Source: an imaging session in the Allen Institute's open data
# A motor cortex neuron that earned water, then did most of its work afterwards

For half an hour, one neuron in a mouse's motor cortex controlled a water port. The task was made 5.5 times harder along the way, yet the port arrived on 164 of 167 trials. That looks like a neuron being trained.

The cell itself tells a less simple story. Its strongest activity came after the water, when it could no longer move anything. It kept pace with the task mainly because its resting brightness crept upward, through steady firing or optical drift, until the port would advance almost by itself. The clearest changes in activity were in other cells. As the mouse's licking grew brief and she began to pass up water, three neighbours joined the response to drinking and two responded sooner and more strongly. Another dropped out for nearly five minutes and then came back.

## The circuit and the task

Layer 2/3 of primary motor cortex is a recurrent network that combines sensory and thalamic input and feeds the deeper output layers. A brain–computer interface tests how precisely an animal can steer this network, by making reward depend on a single "conditioned" cell. In the published version of this task, mice raised that cell's activity about 2.2-fold within 40 trials, while most neighbours changed little (Daie and colleagues, bioRxiv preprint, 2026). Motor cortex also responds to reward itself, in both pyramidal cells and interneurons (Lee and colleagues, eLife, 2022). A conditioned cell can therefore be both a cause of reward and a responder to it.

Here, 27 hand-picked cells were imaged 150 µm deep, 58 times a second, using calcium fluorescence as a stand-in for firing. The mouse was a four-month-old female whose water restriction had begun four days earlier, so she was probably early in training. She carried the gene-editing enzyme Cas9, but the records name no edit, indicator or cell type. A one-minute run of the task preceded the main block described here.

Each trial began with a sound and with the port 7 mm away. Whenever the conditioned cell's brightness exceeded a threshold, the port advanced at a speed proportional to the excess. It had ten seconds to arrive, and a lick within the next two seconds released water. After at least three more seconds, and once the cell was quiet, the port withdrew.

Activity is given as a percentage of each cell's floor, meaning its brightness in the quieter moments of the surrounding minute. A response to water is the change from a few seconds before it to 0.75–2 seconds after it. A cell counts as responding if randomly shifted event times matched its response less than once in 500 tries. The mouse sat in a tube, so there was no running to measure.

## The conditioned cell peaked after the reward

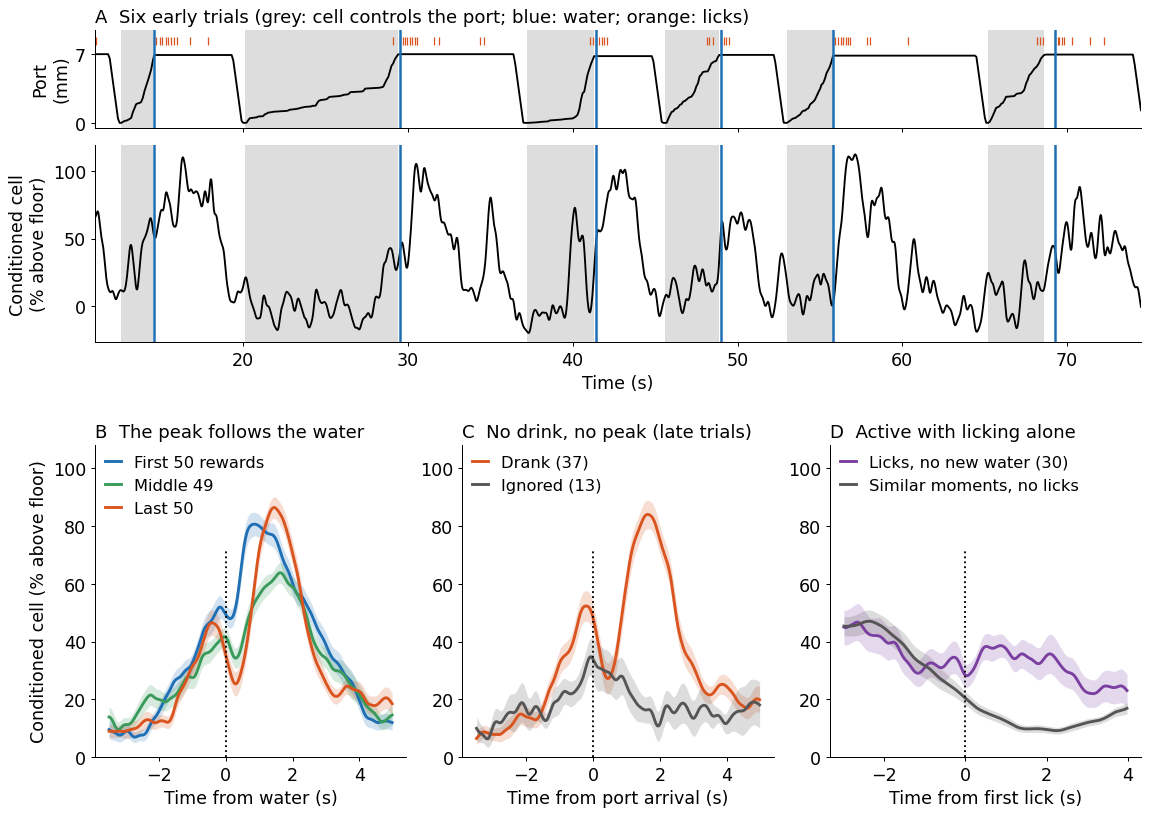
While it controlled the port, the conditioned cell averaged only 15% above its floor. It reached 39% in the last second before arrival, and 71% between 0.75 and 2 seconds after the water (panels A and B). The later level was the higher one on 126 of 149 rewarded trials. Periods of control took up 47% of the session but held 25% of the cell's activity. The three seconds after water took up 25% of the session and held 49%.

This was more than the fading tail of the burst that delivered the port. The signal paused or dipped at the first licks, then climbed again to the largest response of any recorded cell. That response was present from the first rewards, but it was not fixed. It stood 75% above the floor over the first third of the rewards, 59% over the middle third and 77% over the last. Its peak moved from about 0.8 seconds after the water to about 1.5.

The rise before arrival looks like purposeful effort, but the rules guarantee something like it, because a burst is what tends to finish a trial. Imaginary trials started at random moments in the same recording end at about 41%, or 31% with the responses to water cut out. Most of the real 39% therefore needs no effort to explain it. The imaginary trials were no slower, taking a median of 3.7 or 4.5 seconds against the real 4.9. Even the cell's spontaneous activity before the task would have delivered the port in about 2.2 seconds at the easy early setting. The first 16 real trials took 3.8 seconds.

The likely explanation is that the cell already belonged to a circuit engaged by drinking, and that its ordinary fluctuations were enough to earn water. At first there was little to learn.

## A rising floor kept the port moving

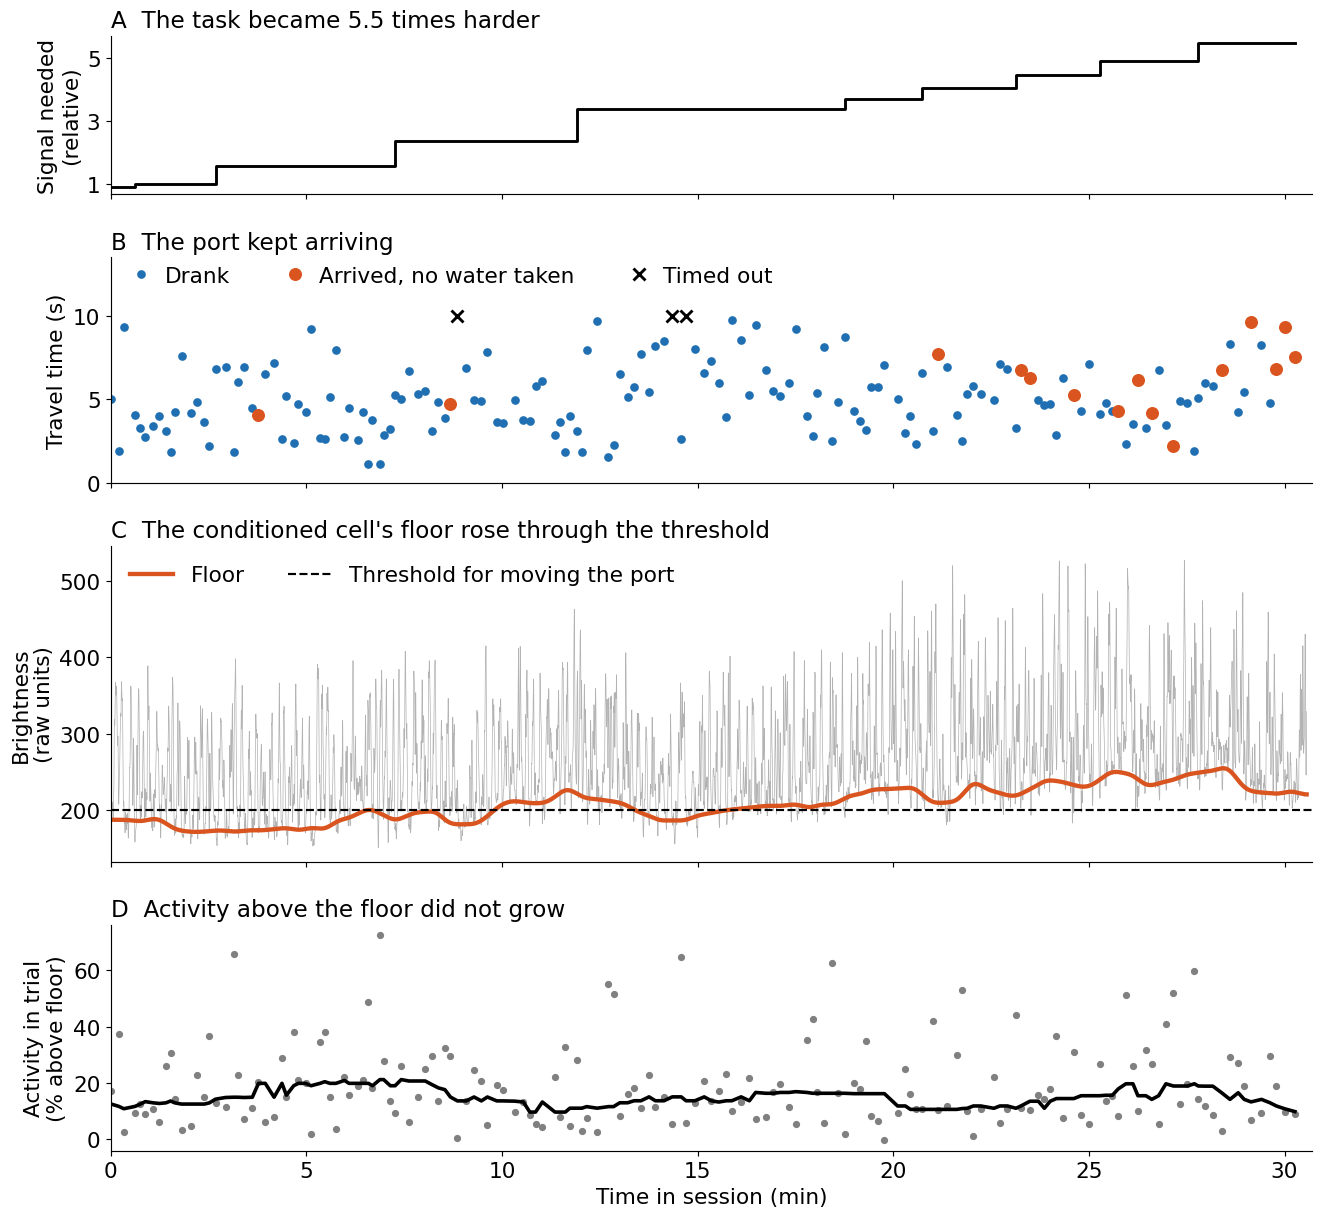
The signal needed to deliver the port was raised in eight steps (panel A). Each of the three large early steps slowed the port, from a median of 3–4 seconds over the preceding ten trials to 5–6 seconds over the next ten. Over the whole session, however, travel time lengthened only slightly: 4.2 seconds in the first 40 trials and 4.9 in the last 40 (panel B). Between those two periods the cell's above-threshold signal grew 2.8-fold.

Most of that growth came from the floor, which rose by 31% and stayed above the threshold from about the sixteenth minute (panel C). Activity on top of the floor averaged 15% early and 16% late, with no trend across trials (panel D). Putting the floor back at its early level removes 79% of the gain in signal. At the resulting speeds, only about 19 of the last 40 trials would have finished in time, instead of all 40. Conversely, the late floor plus measurement noise, with no bursts at all, would have finished about 30.

The port's motion changed accordingly. Early on it covered 47% of its journey in the final second. Late in the session it crept in more evenly, covering 30% in that second.

A higher floor could be real learning, since a cell that fires steadily faster glows steadily brighter. In favour of this, the rise was the second largest among the 27 cells, and the median neighbour did not change. Alternatively, a change in focus or light path may have made the cell easier to see. Neighbours' floors wandered from 27% down to 43% up, and the field drifted about 9 µm sideways. The cell's response to water also ended 30% larger in raw brightness, matching the floor. But the two did not move in step: by mid-session the floor had risen 11% while that response had fallen 11%. This recording cannot separate steady firing from optical drift. Relative to its floor, the cell did not develop the stronger bursts seen in the published task.

## The port's arrival alone evoked little

Late in the session the mouse supplied her own control experiment. On 13 of the last 50 trials the port arrived and she did not lick in time, so no water came. In the first 117 trials she had left only two arrivals unrewarded. Waning thirst is the obvious guess.

On these ignored trials the conditioned cell's second peak was missing. It stood at 18% above its floor, against 76% on the 37 interleaved trials when she drank (first figure, panel C). The other cells, on average, rose by 9% when she drank and fell by 2% when she did not. The widespread response therefore depends on drinking, or on the state that accompanies it. Completing the trial is not enough.

Ignored trials differed beforehand too. The port took 6.8 seconds rather than 4.8, and the conditioned cell reached 25% rather than 44% in the last second. This difference is marginal with so few trials. It hints that part of the cell's early rise reflects getting ready to drink, and that the high floor delivered the port even when the mouse was not preparing for it.

Licking without new water engaged some of the same cells. Across 30 such bouts about eight cells brightened, and the strongest, a licking cell, rose by 23%. The conditioned cell, usually still fading from the previous drink, stopped fading. It held 35% above its floor, against 11% at similar moments without licks (first figure, panel D). That is about half its level after water, so mouth movement may account for a good part of its response. Yet that response was unrelated to the length of the lick bout, and late in the session it peaked about a second after the licking had stopped. Swallowing, another movement or a reward signal could supply the rest.

## Five cells gained responses as licking shortened

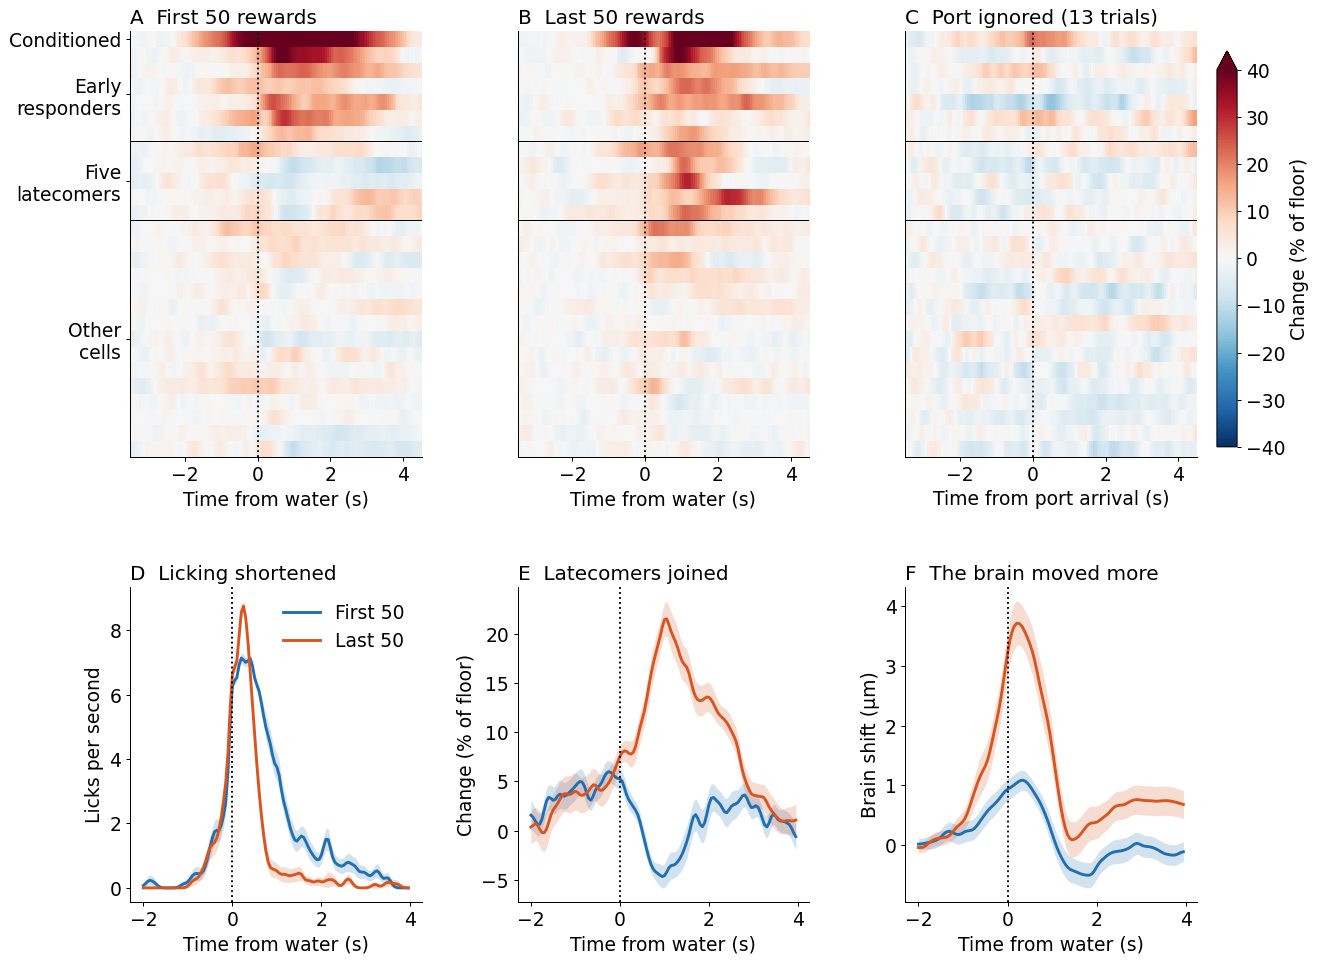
Across the session, 14 of the 27 cells were excited after water. The membership changed, however. Eight cells responded over the first 50 rewards and 14 over the last 50 (panels A and B, one row per cell, with ignored trials in C).

Five latecomers stood out. Their average response went from −2% in the first third of the rewards to about 7% in the middle third and 17% in the last (panel E). Choosing the five on alternate trials and measuring them on the rest gave much the same result. Two were not wholly new, since they already rose by about 10% some 2.5–4 seconds after the early rewards. Their peaks roughly doubled and moved earlier, from 3.4 to 1.1 seconds in one and from 3.0 to 2.3 in the other. The remaining three gained a peak at about one second. An early responder went the other way, from 23% to 4%, though that change is less secure.

The way the mouse drank changed over the same period. Her median lick bout shrank from 1.0 to 0.5 seconds, and from eight licks to five (panel D). Yet the brain's shift at each drink grew from about 1 µm to nearly 4 µm (panel F). She was licking less and apparently moving more forcefully.

Sideways image motion does not account for the growth, though movement in depth cannot be excluded. The numbers above already allow for sideways shifts, and sensitivity to shifts did not predict which cells grew. Two latecomers dimmed by about 30% for part of the first seven minutes, but their responses kept growing long afterwards. Three responded to the start of a trial about as strongly early as late, so they were not simply invisible at first.

One possibility is that these cells are held down during sustained licking and released when it ends. Their responses were indeed larger after short bouts, with a correlation of −0.43. But once the shared trend over time is set aside, this falls to −0.14, which is within chance. Release could explain the earlier timing more easily than the larger size. Another guess is that a less thirsty mouse adds an action after each drink, such as pulling back or wiping her mouth, and that the latecomers report it. A change of this size in a learning experiment could easily be read as plasticity, even if the cells' relation to movement had stayed the same.

## Suppression was brief, and some of it was false

Two of the latecomers were at first suppressed by drinking. Over the first 50 rewards they fell by 12% and 13% of their floor, from the second before the water to about a second after it. Three further cells dipped by 6–8%. The two largest dips were in cells little affected by image shifts, and both had turned into excitation by the last third of the session. Local inhibition recruited by licking could produce such dips, as could the loss of an excitatory input while the mouse holds still to drink.

Three cells also seemed to be suppressed after water across the session as a whole, by 2–6%. In two this was largely an illusion. The microscope moved its measuring outlines to follow the brain only once a second, so after each drink it was briefly measuring in the wrong place. That changed a cell's brightness by up to about 3.5% per micrometre, upward in some cells and downward in others. With this allowed for, those two dips all but vanished. The third cell still fell by 7% over the first 50 rewards, when the brain moved least, and lost its dip later.

The same artefact contributes to the conditioned cell's notch at the first licks. It explains little of the large peak that follows, which was fully present on trials when outlines and brain stayed in register.

## Neighbours responded to the port before the sound

The port began to withdraw about 0.74 seconds before each starting sound, which made it the earliest sign of a new trial. Eight cells brightened during the withdrawal, by 3–10%, and one dimmed by 5%. Three cells rose reliably after the sound, including one of those eight. The conditioned cell responded to neither event. In the first two seconds after the sound it averaged 10% above its floor early in the session and 12% late.

The neighbours' average response at the start of a trial was the same whether the mouse went on to drink or to ignore the port, about 2.6% in both cases. On ignored trials, then, the circuit still registered that a trial was beginning.

These cells probably respond to the sound or touch of the moving port, or to a small orienting movement. Because trials began when the conditioned cell was quiet, a little of their rise could also be a rebound from a quiet moment. Their signal differs from the preparatory activity that Daie and colleagues linked to learning, which was measured before the port withdrew. That study deliberately chose conditioned cells with weak responses to the start of a trial, so the same choice may explain this cell's indifference.

## One cell switched off for five minutes

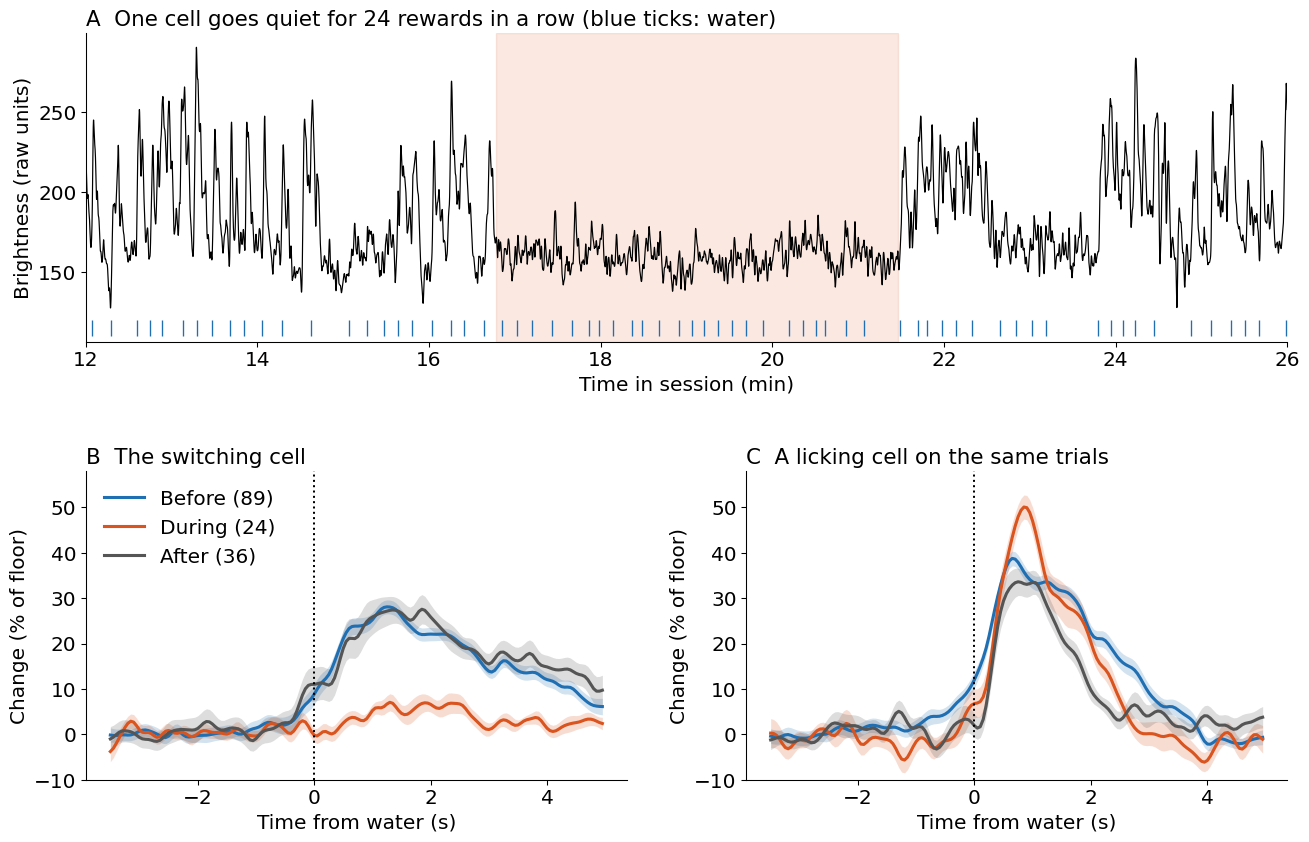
The most unusual cell gave a long response to water, lasting several seconds and averaging 25% over the first 89 rewards. Near the seventeenth minute it abruptly went quiet. For 4.7 minutes and 24 consecutive rewards its response averaged 5%, and its fluctuations between rewards largely vanished too. Then, within a single trial, it returned, and averaged 26% over the remaining 36 rewards (panels A and B). None of 5,000 reorderings of the trials produced so weak a run. Shorter quiet spells appear near the fifteenth and twenty-third minutes.

The rest of the drinking response carried on. The conditioned cell responded by 57% both before and during the gap, and the licking cell by 32% and 36% (panel C). The field moved less than 2 µm sideways at either switch, and the typical neighbour's brightness changed by about 1% as the cell fell silent. A general loss of arousal or focus fits poorly, although a very local optical change remains possible. The mouse took water on every trial of the gap except the last. The cell returned with the first drink after that ignored trial, and its next quiet spell ended the same way, after two ignored trials.

The cell behaves as though its input passes through a gate that stays open or shut for minutes. A plausible guess is posture, which a pause in drinking might reset. If the cell follows a paw or jaw movement that usually accompanies drinking, a new resting position could remove that movement while leaving the licking intact. Sustained inhibition of this one cell would look the same.

## What this session adds

This is one mouse and a small, hand-picked set of cells. Their signals include some light from surrounding tissue, and the only behaviour available was licking and the motion of the port and brain. The proportions describe these cells and should not be taken as a census of layer 2/3.

Within those limits, drinking was the main event for these cells, and it was carried by a lasting core with a changing fringe. The conditioned cell belonged to the core. Its response to water shifted in size and timing but remained the largest, while neighbours joined, faded or switched off within minutes. The port's near-perfect record reveals little of this, and by the end it was arriving whether or not the mouse took the water.

